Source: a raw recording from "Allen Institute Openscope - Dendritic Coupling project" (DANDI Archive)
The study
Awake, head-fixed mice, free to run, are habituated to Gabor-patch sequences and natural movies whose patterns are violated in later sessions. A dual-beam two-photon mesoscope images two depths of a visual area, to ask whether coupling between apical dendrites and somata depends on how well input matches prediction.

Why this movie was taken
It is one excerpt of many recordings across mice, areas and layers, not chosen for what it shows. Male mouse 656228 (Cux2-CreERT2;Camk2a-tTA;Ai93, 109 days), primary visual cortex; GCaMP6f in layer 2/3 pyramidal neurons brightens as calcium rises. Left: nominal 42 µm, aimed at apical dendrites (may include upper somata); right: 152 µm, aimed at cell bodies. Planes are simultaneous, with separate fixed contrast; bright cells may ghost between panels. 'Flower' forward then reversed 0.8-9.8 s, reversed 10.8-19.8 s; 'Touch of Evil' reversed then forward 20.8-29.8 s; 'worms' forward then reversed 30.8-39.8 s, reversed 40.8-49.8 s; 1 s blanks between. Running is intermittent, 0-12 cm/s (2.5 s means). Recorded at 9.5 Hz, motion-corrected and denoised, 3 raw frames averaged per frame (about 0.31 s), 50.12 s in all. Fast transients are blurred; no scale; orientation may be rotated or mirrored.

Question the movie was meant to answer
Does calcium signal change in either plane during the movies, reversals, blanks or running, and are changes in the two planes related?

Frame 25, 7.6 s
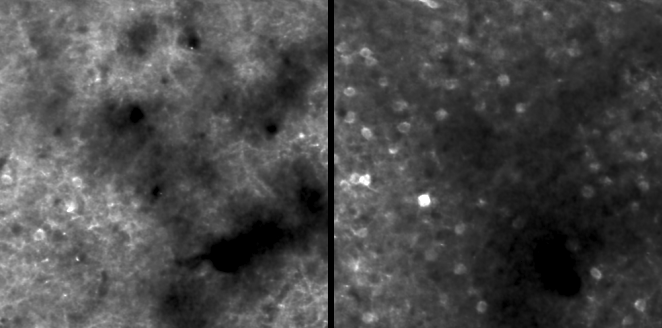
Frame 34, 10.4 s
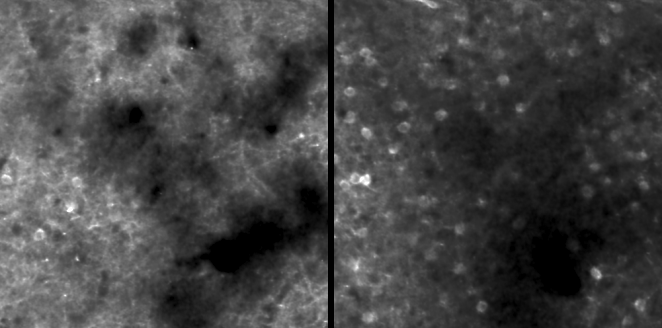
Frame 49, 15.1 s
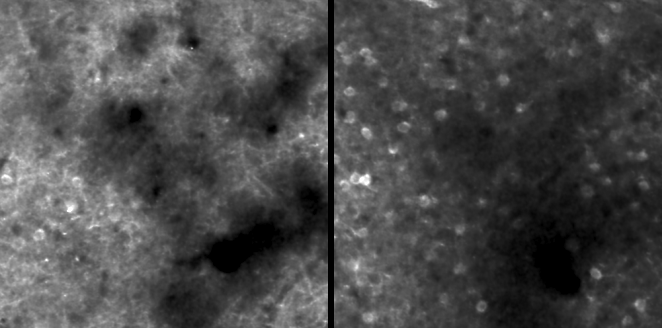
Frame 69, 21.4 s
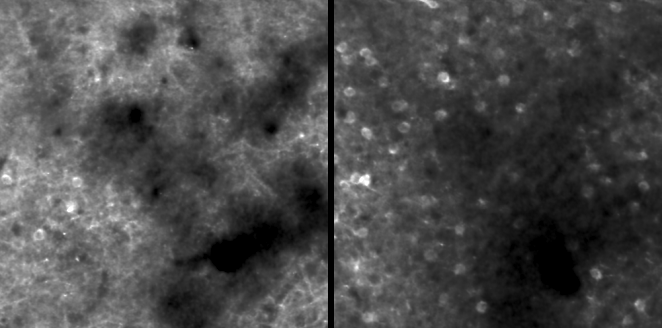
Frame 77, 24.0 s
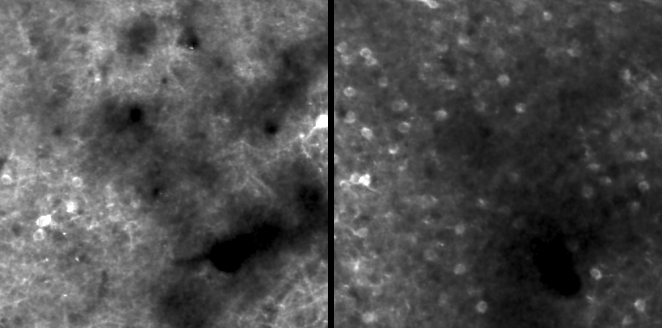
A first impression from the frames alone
Strong bouts have no mirror-time partner in clips that probably play forward and back. Seen: the deep neuron that fires from about 6.6 s is faint through 6.0 s. The upper layer 2 pair that fires at 24.0 s is quiet at 26.8 s. The deep neuron that fires at 28.1 s shows no bout at 22.4-22.7 s. Inference: if each switching clip turns back at its midpoint, the same images recur at mirror times, near 2.7-4.0 s, 26.6 s and 22.5 s for these cells, and none of them answers twice. The flower cell does repeat in the fully reversed clip, at a matching delay. Together this suggests selectivity for motion direction or frame order rather than for image content alone. Adaptation, arousal and spontaneous firing remain alternatives. Palindromic clips would offer an internal test of sequence selectivity that the stimulus design may not have intended.

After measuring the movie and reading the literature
Neurons firing once in a turn-back clip
Four visual-cortex neurons that fired strongly during back-and-forth movie clips stayed quiet when the same image should have come round again, but most strong responses here also failed to return when image and playback direction were both the same, so one showing of each clip cannot tell whether frame order matters to these cells.

Whether these cells prefer one playback direction cannot be decided from this excerpt. The tests that would decide it, the frame table and many trials per clip, are not available.

The silence itself is real: 4 of 4 named cells lack a clear mirror bout, if the clips turn at their midpoint. The deep flower neuron is dark through the forward half, fires from 6.3-6.6 to 8.5 s in the reversed half, and fires again from about 16.4 s in the reversed clip. The upper pair fires at 23.6-25 s and later shows only a 10% shoulder. The deep Touch of Evil neuron fires from 27.7 s with nothing near 22.5 s, though it gave a smaller burst at 24.0 s. Motion and duplicate frames are excluded.

What does that silence mean? Of 33 within-clip mirror opportunities for strong events, none was answered. But only 2 of 15 returned when image and direction were both the same, and 2 of 23 when only direction was reversed across clips. At 13-25% repeatability, four misses are expected with probability 0.57-0.32. One strong cell fires at about the same flower image in both directions, and is silent when the same direction returns.

Several measurements go against unreliability as the whole answer. Same-direction repeats exceed mirror repeats (strict p 0.09, loose pooled 7/37 against 2/68, p 0.009). Loose same-direction repeats also exceed opposite-direction repeats across clips (2/51, p 0.03). These events are correlated and the tests uncorrected, but they leave room for direction preference. The other two recordings do not show that advantage (698808 deep 14/66 against 23/122; 641331 deep 3/25 against 6/40).

In mouse 698808 (LM, layer 5, stationary), forward and reversed Touch of Evil share active deep cells at the same image (0 of 22 shifts as strong). Six cells answer both directions; none answers the forward second pass of the turn-back clip. Four of the six also miss its first pass, so only two can speak for suppression by recent exposure. A different frame layout remains possible.

Most likely, single-trial unreliability plus some clip-internal factor accounts for the silence; that cause is inferred. The nearest paper opened, PMC8397750, already reports sparse, variable natural-movie episodes in mouse V1, and PMC10619982 tests image content against order with scrambled Touch of Evil. No paper on this dataset was found. What remains new is a test, not a result: averaged turn-back trials. The 50 s excerpt, with one showing of each clip, could itself produce the pattern.

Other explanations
1. Motion-direction or frame-order selectivity, about 22% as the main cause, perhaps 30% for the flower cell. FOR: main movie same 7/37 v opposite 2/51, p 0.03, loose and uncorrected; flower cell strong in 2 of 2 reversed passes and 0 of 1 forward. AGAINST: strict 2/15 v 2/23, p 1.0; no such advantage in 2 of 2 other recordings; 1 main-movie cell and 6 cells in 698808 answer both directions; superficial V1 layer 2/3 is weakly direction-modulated (0.22, strongest responders, gratings, PMC7092962).
2. Adaptation on the second pass, about 10% alone. FOR: 2 of 2 cells in 698808 that answered the first pass and both plain clips miss the second; in its shallow plane within-clip mirror is rarer than cross-clip mirror (5/81 v 26/165, p 0.04). AGAINST: deep plane shows no significant difference (p 0.23); it cannot explain the flower and deep cells, silent on the FIRST pass.
3. The clip does not turn at its midpoint, about 20%, can coexist with the others. FOR: in 698808 the second half of the turn-back clip does not resemble the forward clip (diagonal -0.109, rank 28/35). AGAINST: flower repeats at equal delay. A switch to the reversed film's tail, or a response timed from clip onset, gives the same match.
4. Running or arousal, about 8%: mean activity correlates weakly (r 0.21 deep, 0.42 shallow, 20 bins). Not tested per cell.
5. Crosstalk, motion, display, about 2%: ghosts only (flower cell ghost).

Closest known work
Nearest opened: PMC8397750 (opened). Mouse V1 natural-movie responses are sparse episodes with high trial-to-trial variability. Same: sparse, variable bouts. Differs: no reversed playback in the passages read.
PMC10619982 (opened): movie-fields to 'Touch of Evil', continuous against scrambled frames; visual-area selectivity largely survives scrambling. Same: film, and image content against order. Differs: Neuropixels; no turn-back clips in the passages read.
PMC7092962 (opened): direction selectivity is weakest in superficial V1 layer 2/3. Differs: gratings.
PMC10860604 (opened): predecessor study. Differs: stimuli.
PMC8295255 (opened): rat visual areas with movies; discusses adaptation. Differs: species, question.
PMC10192216 (abstract only): predecessor dataset.
Left as new: only the turn-back clip as a within-trial test, a design idea without a result here.

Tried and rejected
Population-vector correlation to prove the turn-back layout: dominated by slow shared state and neighbouring clips, inconclusive in the main movie. Loose detection with amplitude-only matching gave false mirror hits from bout decay; rise-based hits replaced it. Sliding-window overlaps reuse events; the same-direction flower excess there (5 observed, 0.8 expected, deep) is illustrative only. My earlier claim that six direction-blind cells show second-pass suppression was narrowed to two, because four miss the first pass too. Gabor movies were not opened: no turn-back clips. The relation between the two planes was not pursued. Search limit reached at a check.
RAW-DATA PROCESSING: averaging 3 frames (0.31 s) blurs onsets but cannot erase bouts lasting over 1 s. Author denoising could weaken small responses. Clipping shortens peaks, not absences. The 50 s excerpt, one presentation per clip, can produce the pattern by itself, since unreliable cells are seen once.

